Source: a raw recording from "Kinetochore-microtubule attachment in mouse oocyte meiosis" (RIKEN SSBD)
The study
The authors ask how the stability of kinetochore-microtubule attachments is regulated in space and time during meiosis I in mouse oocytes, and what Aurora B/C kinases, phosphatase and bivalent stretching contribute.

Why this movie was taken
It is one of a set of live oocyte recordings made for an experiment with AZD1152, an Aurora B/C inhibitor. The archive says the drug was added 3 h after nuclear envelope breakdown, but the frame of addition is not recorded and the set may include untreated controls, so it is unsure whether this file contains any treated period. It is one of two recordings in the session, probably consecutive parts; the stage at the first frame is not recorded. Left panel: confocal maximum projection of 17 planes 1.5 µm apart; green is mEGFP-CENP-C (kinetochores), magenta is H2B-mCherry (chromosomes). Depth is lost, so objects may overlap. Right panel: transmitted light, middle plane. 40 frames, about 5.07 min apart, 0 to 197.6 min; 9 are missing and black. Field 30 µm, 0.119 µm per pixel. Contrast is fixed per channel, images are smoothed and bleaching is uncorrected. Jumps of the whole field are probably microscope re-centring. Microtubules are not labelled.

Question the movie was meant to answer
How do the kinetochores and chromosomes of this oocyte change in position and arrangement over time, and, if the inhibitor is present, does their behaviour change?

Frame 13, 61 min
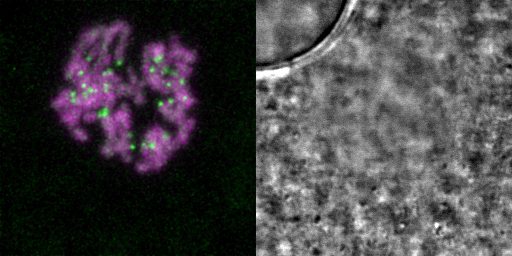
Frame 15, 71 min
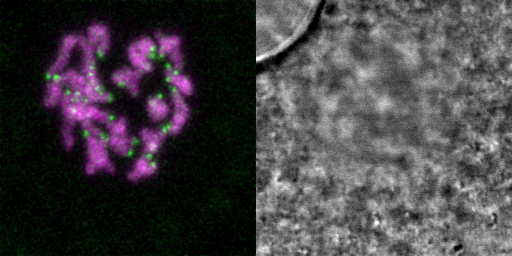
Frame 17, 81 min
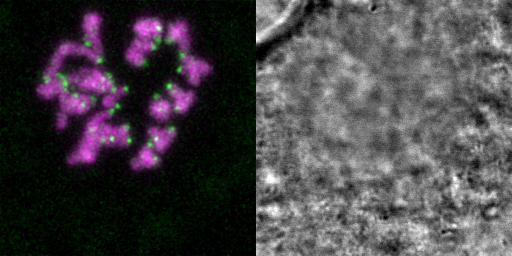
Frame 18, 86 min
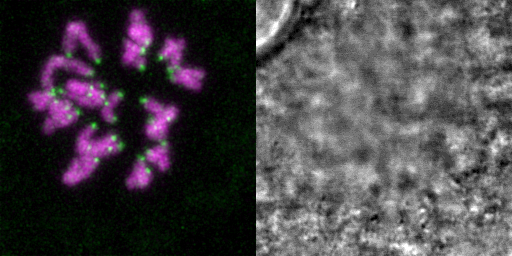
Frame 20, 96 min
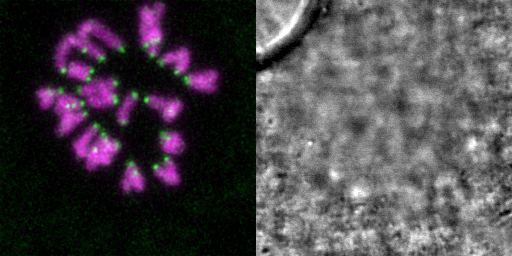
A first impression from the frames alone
CENP-C coats chromosome arms after envelope breakdown and then leaves while kinetochore foci persist. Before breakdown CENP-C is confined to foci with a faint nucleoplasmic pool. At 61 min the arms also carry it, and the earlier notes put the rise at about fourfold since 46 min, while H2B rises by only about a third. The coat falls to less than half by 132 min although chromatin keeps compacting, which should concentrate a passive label. CENP-C is known mainly as a centromere protein, so a timed, transient arm association is unexpected from the background. Cytoplasmic excess reaching chromatin, then being displaced by compaction, phosphorylation or competition, is a guess. Overexpression of the tagged protein is the main ordinary explanation.

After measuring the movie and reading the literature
Tagged CENP-C briefly floods whole chromosomes in oocytes
In both of the two mouse oocytes filmed through this stage, an injected fluorescent version of the centromere protein CENP-C appeared all along the chromosomes within 10-15 minutes of the nuclear envelope opening and then faded over about 2-3 hours, while the centromere spots remained; excess injected protein is the likeliest reason, but this was not tested.

What was not tested comes first: no low-dose, endogenous CENP-C, H2B-free or FRAP data exist here, so the cause is inferred. The arm label itself was seen in 2 of 2 oocytes filmed through envelope breakdown, in one session with one probe.

During prophase the green CENP-C is in a few bright clusters with a faint nuclear haze. At 46 min the haze has dispersed (net 3.6 to 1.4), as expected if the envelope has opened, yet the condensing arms are still dark. At 61 min every chromosome is labelled along its length, at 37-42 units. Total chromatin GFP/H2B triples while total H2B is unchanged, so neither compaction nor the maximum projection made the jump. The first reader's fourfold was too low. Two frames inside the jump are missing. The label then falls to 17 at 132 min and 8 at 198 min, with an arm/H2B half-life of about 45 min, or 33 min if the largest possible H2B leak is removed. Kinetochore foci change little: -7% overall, -18% from their peak.

Bleed-through is at most 3.4% of H2B, small at the peak but perhaps over half of the last residue. The GFP/H2B ratio is even from chromosome edge to centre, so this is label throughout chromatin, not a surface shell.

The second oocyte, L6, goes from 0.9 to 32.5 units in 10 min and ends at 11.5. Several L6 measurements do not fit neatly. The fall is slower, with a half-life of 70-90 min, and dips and recovers; the nearby cytoplasm does not drop at the rise; and the foci gain enough that transfer from arms to kinetochores could explain part of the loss. In L13 foci show no net gain. L19, ending around breakdown, has no arm label. L16, starting later, has weak arm label that rises somewhat before falling. Drug action is unlikely in both positive oocytes, since 3 h after breakdown lies beyond their last frames (inference from the archive note).

The likeliest explanation, about 60%, is excess tagged protein binding general chromatin at M-phase entry. Its removal needs something more: phosphorylation, competition or degradation. A real, regulated change in CENP-C selectivity is not excluded (about 18%).

The source paper could not be read. The nearest paper opened, PMC4507009, uses nearly the same probes and displays kinetochores peak-enhanced and background-subtracted, which would hide this label; the passages read do not mention it. What is left as new is the timed arm label itself, with this injected probe.

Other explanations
1. H2B bleed-through. For: GFP follows H2B within a frame. Against: the ratio falls 8-fold while H2B rises and is 0.034 just before the jump. Under 3% as the main cause; may supply over half of the last residue.
2. Photobleaching. For: foci drop 18% from their peak in L13. Against: foci half-life 934 min versus 44 min for arms. Exchange at foci is unmeasured. About 3%.
3. Projection, crowding or halo. Against: total GFP/H2B triples at constant total H2B; halo at most 4.8 units. About 2%.
4. Gain or focus change across black frames. Against: foci and background steady, and L6 repeats. About 2%. A depth problem is plausible for L6, whose total H2B keeps rising (0.55 to above 0.87 million), so its decay rate is less reliable.
5. Transfer from arms to kinetochores. L13: top-40 foci total 79,000 -> 96,000 -> 73,000, no net gain, against an on-chromatin loss of about 396,000. L6 goes the other way: 40,000 -> about 100,000 while chromatin loses about 128,000, although only 24 foci were resolved at first. So transfer is not the main route in L13 but could matter in L6. About 10% as the main cause.
6. Regulated, endogenous-like transient arm binding. Not excluded. About 18%.
7. AZD1152. Breakdown plus 3 h falls after both recordings end, if the archive timing holds. About 2%.

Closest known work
NEAREST: PMC4507009 (passages opened). Same: mouse oocytes, 2mEGFP-CENP-C and H2B-mCherry mRNA, live meiosis I. Differs: no mention of arm label in the passages returned; its kinetochore panels are 'peak-enhanced and background-subtracted', which would hide a diffuse label. Left as new: the timed arm label and its decay, in 2 oocytes, with this probe.
PMC10721191 (passages opened): Drosophila oocytes; overexpressed CID spreads on meiotic chromatin and appears to recruit CENP-C there. Differs: driven by CID, fixed tissue, no timed rise and fall.
PMC6883791 (passages opened): CENP-C overexpression compacts CENP-A chromatin in human cells; its central domain did not cluster H3 chromatin in vitro, which does not help the H3-binding idea.
PMC13679647 (passages opened): mNG-CENP-C live in mouse prometaphase I, measured at kinetochores; arm label not mentioned in the passages returned.
PMC7253481 (passages opened): tdTomato-CENP-C mRNA used in mouse oocytes.
PMC5472775 (passages opened): CENP-C nucleosome-binding domains; no arm label found.
PMC4755749 (searched for CENP-C): no match.

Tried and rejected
Bleed-through, bleaching, gain change, projection and focus halo were measured and rejected as main causes. A surface-shell geometry was rejected at this resolution. Depletion of nearby cytoplasm was dropped as support, because L6 does not show it at the rise. An earlier estimate of a 10,000-25,000 unit gain by foci was replaced by direct sums. A second rise of arm signal at anaphase I in L16 (frames 37-49) was unreadable because foci and chromosomes crowd. Absolute comparison between movies was not made (contrast set per movie). All ten searches were used; none found a report of transient arm CENP-C in oocytes.

